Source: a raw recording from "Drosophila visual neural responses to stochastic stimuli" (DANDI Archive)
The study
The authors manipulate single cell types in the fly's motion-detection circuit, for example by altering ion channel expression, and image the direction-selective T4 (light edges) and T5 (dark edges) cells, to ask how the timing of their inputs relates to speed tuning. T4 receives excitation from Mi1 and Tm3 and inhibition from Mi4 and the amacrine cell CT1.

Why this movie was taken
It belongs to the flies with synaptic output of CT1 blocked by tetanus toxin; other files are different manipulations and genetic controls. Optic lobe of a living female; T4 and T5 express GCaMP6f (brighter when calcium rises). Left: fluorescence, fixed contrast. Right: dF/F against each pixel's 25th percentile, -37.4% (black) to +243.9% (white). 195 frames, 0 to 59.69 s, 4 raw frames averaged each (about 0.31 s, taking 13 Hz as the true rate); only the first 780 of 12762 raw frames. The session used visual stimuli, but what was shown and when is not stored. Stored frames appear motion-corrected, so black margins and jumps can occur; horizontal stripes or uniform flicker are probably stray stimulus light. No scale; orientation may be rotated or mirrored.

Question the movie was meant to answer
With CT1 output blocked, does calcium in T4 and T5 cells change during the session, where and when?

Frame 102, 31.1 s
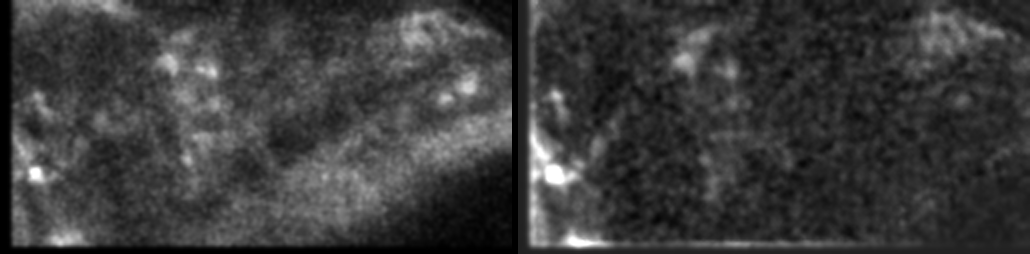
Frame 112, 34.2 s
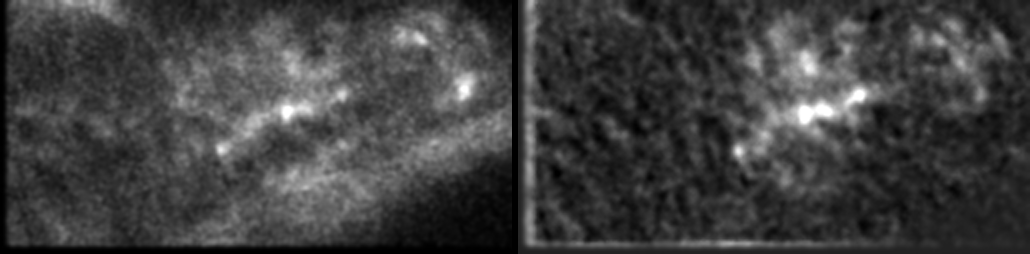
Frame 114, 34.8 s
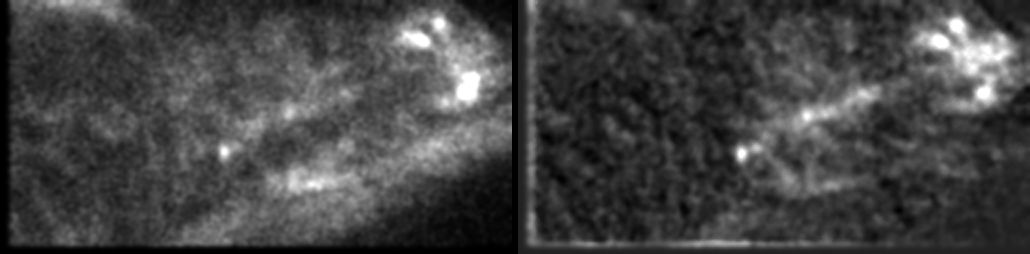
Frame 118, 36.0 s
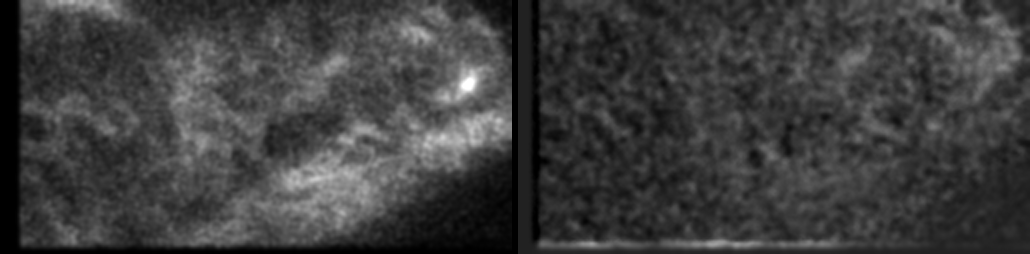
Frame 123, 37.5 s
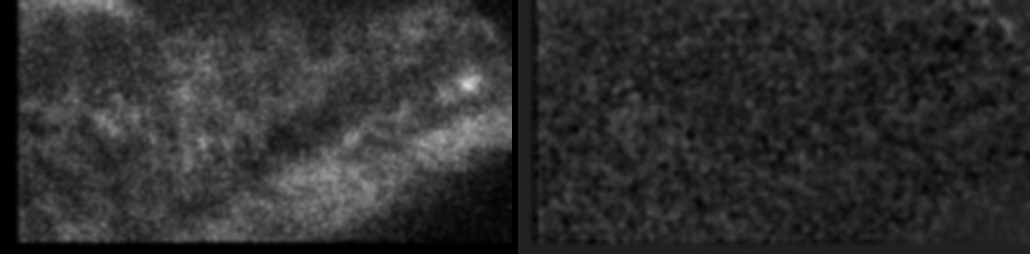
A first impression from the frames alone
T4/T5 excitation skips a territory that responds about two seconds later. At 32.3 s the column and the chain near the arc are both active in dF/F, while the neuropil between them is near baseline. That middle ground (the oblique row and the meshwork above it) flares at 34.2 s, after both neighbours have faded. A single edge crossing one retinotopic map should excite the middle before the far side. This qualifies the notes' simple sweep reading. Inference: the section may cut two interleaved layers, directional subtypes or T4 and T5 together, or two stimulus passes may follow each other.

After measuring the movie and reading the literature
Middle patch of motion cells fires after neighbours
Once, in one fly, a central patch of motion-sensing nerve tissue stayed quiet while patches on both sides lit up, then fired about two seconds later; the likeliest reason, not tested here, is that the slice cuts several overlapping maps of visual space.

The sequence is real but happened once: 1 of 5 luminance transitions in this fly, 1 of 6 movies. The test that would explain it, aligning pixels to the stimulus log, cannot be run. A substitute, matching this fly's activity to the clock shared by other flies, was not significant (p 0.085).

What is seen. Calcium rose in the left meshwork at 30.8 s, crossed the column (32.0 s) and reached the chain near the arc (32.6 s). Tissue between stayed near baseline (0.04-0.08 against 0.03). By 33.5 s the column had faded and the chain was down to 0.14. The middle then rose and peaked at 34.2 s (mid 0.99, row 1.15), followed by the lower band and arc at 35.1 s. Stable registration and structure exclude a jump or defocus, and 0.31 s averaging cannot make a two-second delay.

'Skips' assumes that image order is visual-field order in one map. Three measurements make that doubtful. The column is swept smoothly, but the middle lights almost at once, so it does not continue the sweep. Where they meet, tissue responds in both events with different fine patterns: correlation -0.03 to 0.30 between events against 0.65-0.90 within one. The strongest parts of the two territories are disjoint, although weak margins overlap near chance. Interleaved maps fit this; layers, subtypes and T4 identity remain untested.

Four other flies carry a shared background-light waveform, aligned within two bins. If it applies here, both events fall on one dark-to-bright rise with no reset, which weakens two complete light-edge passes. Against relying on it: this movie shows no such light (corr -0.19), and the rise may have two steps that match the two events. Separate stimulus components, or one edge crossing successive screens, therefore stay open.

A CT1-specific cause is unsupported. A Tm3 control has a weak bout near 32 s and a strong one from 33.8 s, with overlapping territories. The second testable CT1-blocked fly is ambiguous: its overlap is below or above chance depending on the window, so I no longer count it against the idea.

PMC8769539 gives a sufficient ordinary framework: retinotopic layers, overlapping subtypes and abrupt tuning boundaries. What is left is one unexplained sequence, not a principle. The source paper could not be opened, so whether it plots this is unknown. Verdict: confirmed observation; the first reader's multiple-layer or multiple-pass inference is plausible and only partly supported.

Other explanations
TWO STIMULUS COMPONENTS (about 30%). For: luminance may rise in two steps (32.0 and 33.8 s; also 8.3 and 10.2 s), matching A and B; seam tissue responds twice; the Tm3 control has two bouts. Against: no luminance reset between; steps are small and could be one edge crossing successive screens, or leaked signal. Compatible with several maps.
INTERLEAVED T4 AND T5 (about 8%). For: the line labels both. Against: one rising transition should drive T4 only; rests on the borrowed clock.
SPONTANEOUS ACTIVITY OR FLY MOVEMENT (about 9%). For: single occurrence; clock test not significant in this fly. Against: ordered column sweep; stable registration.
CT1 BLOCK ALTERS LOCAL LATENCY (about 2%). Against: two-part timing exists in a control. The other CT1-TNT fly is ambiguous, not a refutation: overlap/chance 0.63-0.95 or 1.41-1.71 depending on the window.
MIDDLE ACTIVE BUT OUT OF FOCUS DURING A (about 1%). Against: reference structure stable; middle 0.04-0.08 against 0.95-1.15 later.

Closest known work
NEAREST OPENED: PMC8769539 (passages). GCaMP6f in T4/T5 axon terminals during ON and OFF edges; retinotopic tuning maps in lobula-plate layers, six subtypes covering overlapping visual space, abrupt tuning changes at subtype boundaries. Same: neighbouring territories in tissue can belong to different maps. Differs: stimuli known; no skipped-middle sequence in the passages read. Left as new: only this one unexplained sequence, no principle.
PMC5047565 (passages): regions of T4/T5 terminals activated by different directions are distinct with partial overlap. Gratings; no edge latency.
PMC12488493 (passages): T4 receives input in medulla M10 and projects to one of LOP1-4; anatomy and electrophysiology.
PMC10522332 (passages): images T4/T5 at 6-13 Hz, three screens spanning 270 degrees, ROIs sorted by light against dark edges. Whether these sessions used that set-up was not verified.
PMC5582866 (not opened; abstract only): T4/T5 subtypes.

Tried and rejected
Motion or focus artefact: rejected. One smooth wave across the image: latency fit R2 0.11 for A and 0.03 for B. Same elements firing twice at the seam: disfavoured, with within-event correlation as positive control. Repeat in this movie: not found; middle peaks only 0.20-0.29 at the other four transitions, and those at 49.8 and 56.6 s coincide with rises in nearly all regions. Stray light within this movie: not detectable. My earlier territory comparison used windows set from the main movie and different thresholds; redone with windows per movie, the Tm3 control still overlaps above chance (1.59-2.38; only 5 SD at the highest threshold), but 2355 becomes ambiguous, so it is withdrawn as evidence. Dim movies 3087, 2844 and 2841 are dominated by background light and cannot test territory.

